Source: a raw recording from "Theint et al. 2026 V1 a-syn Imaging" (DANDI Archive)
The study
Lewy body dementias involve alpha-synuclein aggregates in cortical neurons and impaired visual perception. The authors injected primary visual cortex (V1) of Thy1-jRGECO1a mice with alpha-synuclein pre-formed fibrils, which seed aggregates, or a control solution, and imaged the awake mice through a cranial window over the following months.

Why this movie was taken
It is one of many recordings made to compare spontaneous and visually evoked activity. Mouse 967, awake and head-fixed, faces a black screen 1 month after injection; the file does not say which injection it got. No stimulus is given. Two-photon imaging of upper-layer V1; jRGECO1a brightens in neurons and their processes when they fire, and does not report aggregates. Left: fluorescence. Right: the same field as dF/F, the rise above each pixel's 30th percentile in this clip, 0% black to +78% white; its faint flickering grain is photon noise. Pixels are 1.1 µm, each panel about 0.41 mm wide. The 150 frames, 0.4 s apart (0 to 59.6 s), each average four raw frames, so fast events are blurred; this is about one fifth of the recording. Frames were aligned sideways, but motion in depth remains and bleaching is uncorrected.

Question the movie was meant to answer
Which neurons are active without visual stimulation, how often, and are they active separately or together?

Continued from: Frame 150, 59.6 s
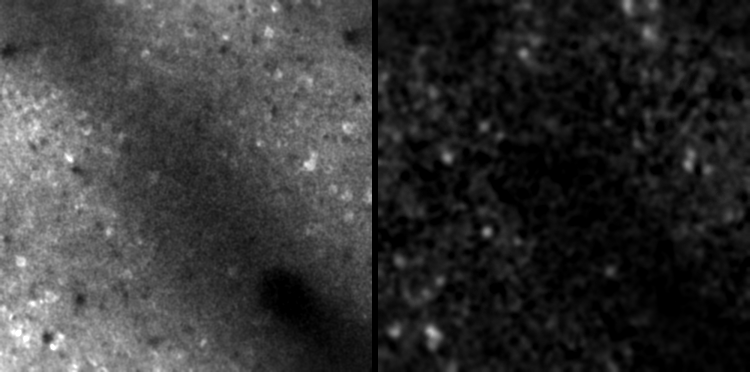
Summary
Upper-layer V1 is a recurrent network in which spikes admit calcium, jRGECO1a brightens, and clearance dims it quickly, halving the signal in 0.11-0.18 s in V1 of this mouse line (PMC6181368). Strong somatic peaks here typically halve within 0.4 s and lose about four-fifths in 0.8 s. With only a black screen, recurrent, thalamic and arousal-related inputs probably drive the firing. In this minute V1 fired sparsely: a typical 0.4 s sample holds about ten somata more than 20% above their own local baseline, ranging from two or three in lulls (35.6, 50.0 s) to about two dozen at 29.2-29.6 s. A left-margin neuron and a partner 0.23 mm away, across the vessel shadow, fired together again and again (8.8, 11.6-12.0, 14.0, 24.8, 29.6, 33.6, 46.8 s). The neuropil rose by 13-16% within 0.4 s at 5.6, 33.6 and 53.6 s and fell about 12% below baseline at 32.4 and 50.0 s. Most of these swings came without loss of tissue sharpness, so depth motion does not explain them; shared neuropil activity is likely, although a change in illumination cannot be excluded. Motion did blur 5.2, 47.6 and 57.2-57.6 s, when new spots are unreliable.

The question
The movie answers this partly. Active neurons lie on both sides of the vessel shadow, and most labelled cells are quiet at any moment. About 170 somata gave clear rises, usually one to seven bouts each in the minute (median three), and about two-thirds of bouts lasted a single 0.4 s sample; averaging blurs events, so these are rough minimum rates. Firing is neither fully separate nor population-wide. The number of active somata varies more than it would if each neuron kept its own rhythm independently, and tends to rise with the neuropil, yet few cells join any one event. A few pairs recur well beyond chance alignment, including the left-margin neuron with its distant partner (correlation 0.7, against at most 0.34 when one trace is shifted in time) and a top neuron with one at the shadow's far edge, 0.18 mm apart (6.0-6.8, 18.8-19.2, 52.8-53.2 s). With the injection unknown, nothing here shows an effect of alpha-synuclein.

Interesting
Firing duration differs between neurons. Most rises end within a second, whereas one top neuron stays raised from 49.6 to about 55 s and on and off to 58.4 s. The sensor clears far too fast to hold that signal, so continued spiking is the best explanation, from sustained input or cell type. I am fairly sure of the difference; full-rate imaging with targeted electrical recording would give spike counts.

Coactivity seems selective rather than local. The trio at 18.0 s and four cells at 42.4 s each lie within about 85 µm, but across the field cells within 60 µm are no more correlated than chance, while the best pairs include cells 0.18-0.23 mm apart. Long-range shared input or ensemble membership could explain this. Confidence is moderate, because comparing cells with their surroundings may hide very local coupling; the full recording and volumetric imaging would test it.

The neuropil fluctuates together over the 0.4 mm field, more coherently than the cells do. In other V1 recordings neuropil was likewise coherent over at least 0.2 mm while cell pairs were only weakly correlated (PMC5519560). It may report common input that only a few somata convert into spikes. Pupil and running records, with a calcium-independent reference signal, would separate arousal from optical causes.

